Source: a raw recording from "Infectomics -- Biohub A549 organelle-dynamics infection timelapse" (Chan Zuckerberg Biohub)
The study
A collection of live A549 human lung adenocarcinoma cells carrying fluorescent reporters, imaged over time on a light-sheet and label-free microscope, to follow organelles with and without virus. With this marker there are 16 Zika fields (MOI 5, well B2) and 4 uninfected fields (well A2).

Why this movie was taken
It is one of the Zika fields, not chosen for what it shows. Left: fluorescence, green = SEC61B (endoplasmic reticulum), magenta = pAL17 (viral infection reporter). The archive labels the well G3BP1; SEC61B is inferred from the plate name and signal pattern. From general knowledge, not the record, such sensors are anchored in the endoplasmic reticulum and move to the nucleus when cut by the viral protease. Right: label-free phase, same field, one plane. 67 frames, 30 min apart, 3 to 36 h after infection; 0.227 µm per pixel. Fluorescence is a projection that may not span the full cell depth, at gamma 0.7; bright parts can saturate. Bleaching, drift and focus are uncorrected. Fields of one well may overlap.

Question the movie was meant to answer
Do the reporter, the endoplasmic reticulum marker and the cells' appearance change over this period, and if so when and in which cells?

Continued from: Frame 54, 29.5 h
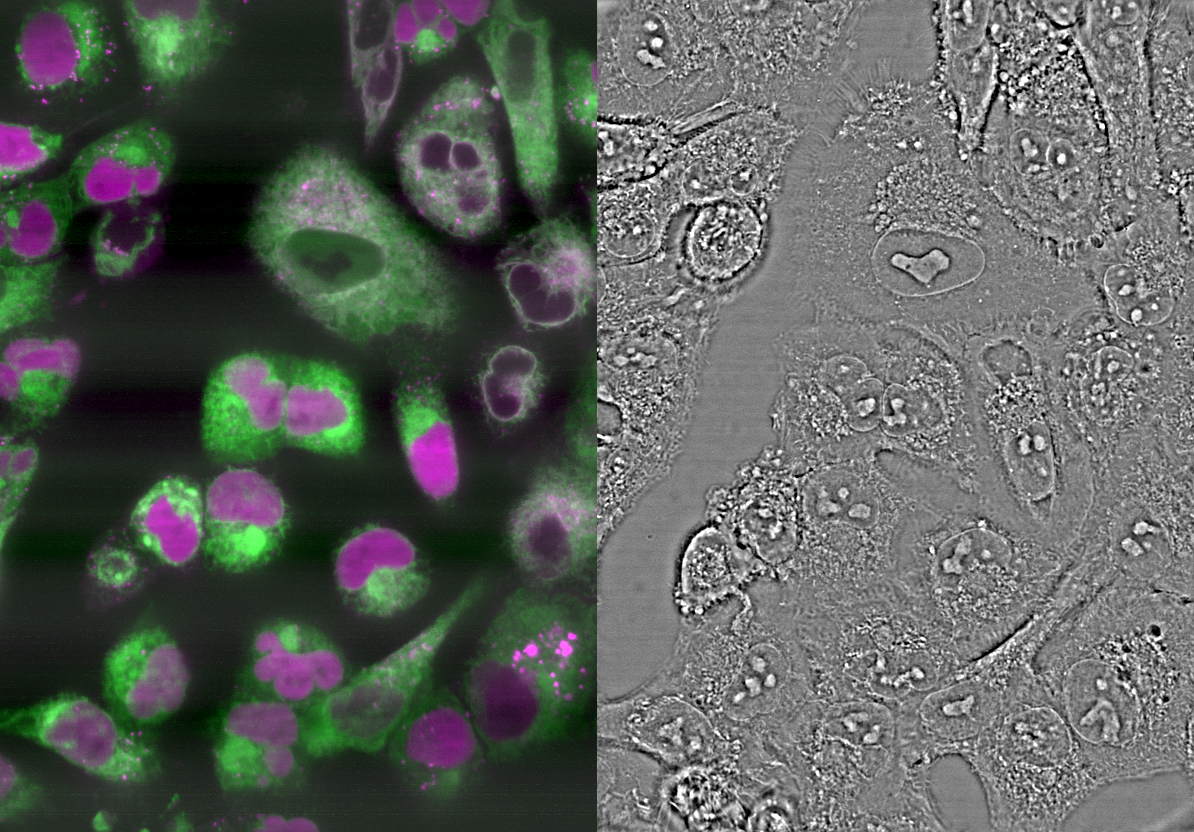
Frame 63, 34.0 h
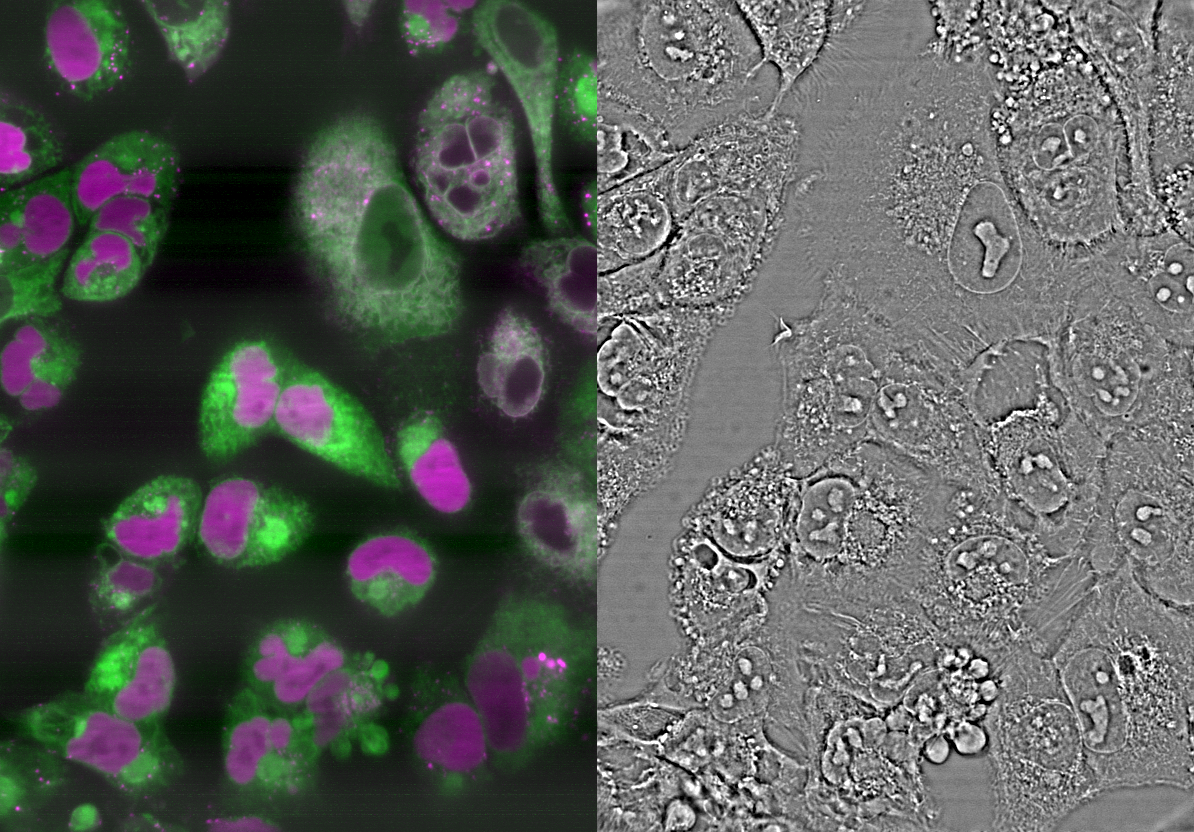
The prolonged mitosis at the gap ended in division, ruling out the death I left open. Two rounded cells lie there at 30.0 h, about two hours after the envelope opened. Reporter begins to refill their nuclear areas by 30.5 h, and by 34.0 h both are flat with curved, reporter-filled nuclei and folded ER. This again fits an import-competent, probably cleaved pool recaptured after mitosis. The small refractile companion from the earlier division also respreads with a nucleus, so it was not simply failing, though large, smooth vacuoles or fluid-filled pockets now lie along its border with its sister.

An elongated SEC61B-rich cell in the lower cluster, near the stressed cell, fares worse: still a spindle at 33.0 h, it has retracted by 34.0 h into a cluster of ER-filled blebs. Apoptosis is likely, but its nucleus persists and blebbing can reverse, so virus is unproven as the cause.

The large gap-side cell turns its nucleus about a quarter turn, mainly between 31.0 and 32.5 h, while its ER stays spread and its nucleus reporter-poor. Cells therefore still differ sharply in apparent protease activity.

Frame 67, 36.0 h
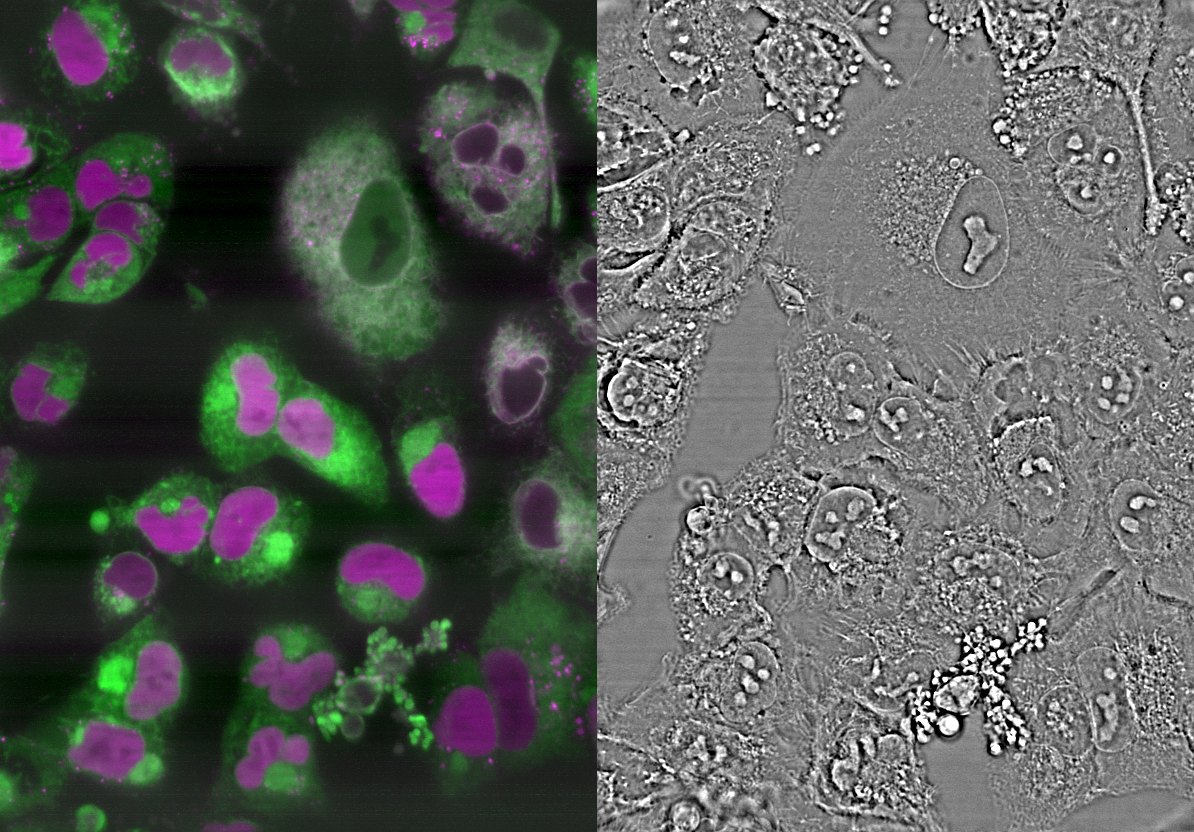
The elongated SEC61B-rich cell near the stressed cell completes its collapse, so the apoptosis I thought likely at 34.0 h is now well supported. Its large blebs give way to a dense granular cluster around a shrunken nuclear compartment by 34.5 h. By 36.0 h it has broken into strings of small ER-filled bodies, resembling the beaded protrusions that help dismantle apoptotic cells elsewhere. Its nucleus also loses most of its reporter, fitting envelope leakage. The cause remains unproven, and some uninfected cells fragment in the same way.

Injury is not always fatal. The formerly refractile companion loses the large vacuoles or pockets at its border and keeps a round, reporter-bearing nucleus, while ER-lined globules appear beside it and its neighbour, probably shed blebs. In the stressed cell, reporter clumps disperse into small puncta as the dark vacuoles fade.

Compact ER and reporter-filled nuclei persist in many cells, but the large gap-side cell and the cell with several nuclear compartments stay reporter-poor. The late change is therefore asynchronous, consistent with Zika protease activity that differs between cells; different reporter expression could contribute.

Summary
A549 cells keep their ER as a network continuous with the nuclear envelope, take it apart and rebuild it at each mitosis, and can have it remodelled by viral replication. From 3 to about 12 h the cells mainly migrated and divided, while reporter stayed on ER and in puncta above a weak nuclear baseline. Nuclear reporter then rose cell by cell: first in one elongated cell across the gap (from about 11 h, above its starting level by 14.5 h), in several others by 16-20 h, and in many by 22.5 h. SEC61B gathered into a compact mass in a nuclear hollow in the first cells at about 17-18 h and in more later. This fits Zika protease cutting plus ER remodelling, both known from other work; a similar dengue reporter begins to move at about 8 h (PMC9640912), and Zika replication membranes cluster beside the nucleus in A549 cells (PMC13288479). Cells still divided at 27-30 h, some quickly refilling their nuclei with reporter. One reporter-filled cell broke down at 21-22.5 h and another fragmented at 34-36 h, probably by apoptosis. The stressed, vacuolated cell survived.

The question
Yes, all three readouts change, asynchronously. Nuclear reporter starts to rise between about 11 and 20 h depending on the cell and is widespread by 36 h. Compact ER beside indented nuclei appears from about 17 h, mainly in reporter-rich cells. Two uninfected fields of another well show neither: nuclei keep the baseline, exceeding it little even in the brightest expressers, and ER stays spread. Phase shows less: affected cells stay spread, and death is limited and also occurs without virus. The large gap-side cell and the cell with several nuclear compartments remain reporter-poor. Single cells are not stained for virus, so infection of each is inferred. In some nuclei ER moving off or focus contributes, but in several SEC61B stays flat while reporter rises.

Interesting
1. The large gap-side cell loses its dense reporter patch between 3 and 36 h, yet its nucleus never fills and its ER stays spread. Reporter also fades in uninfected fields, so bleaching or turnover may explain much of the loss; the cell may be uninfected or resistant. Confidence is high for the pattern, low for the cause. Staining for NS3 and double-stranded RNA at the end would test this.

2. Daughters of a reporter-poor cell stay reporter-poor after mitosis (28-29.5 h), whereas two reporter-rich cells stay in mitosis for about two hours, against about one for most earlier divisions, and their daughters recapture nuclear reporter by 28-31 h. This suggests a cut, import-competent pool, and that apparently infected cells divide, perhaps slowly. Zika disturbs centrosomes and spindles in other cells (PMC5303270). Confidence is moderate for the pool, low for the delay, with so few divisions. A cleavage-resistant reporter and timing mitoses across infected and uninfected wells would test it.

3. One cell keeps several nuclear compartments from about 17.5 to 36 h, after a mitosis near 16 h whose furrow appeared and then faded. Failed cytokinesis with missegregation is plausible, while lobes joined out of view remain possible. Uninfected cells also show divided or lobed nuclei, so a viral link is weak. Confidence is moderate for persistence, low for origin. DNA and lamin imaging in three dimensions would test it.

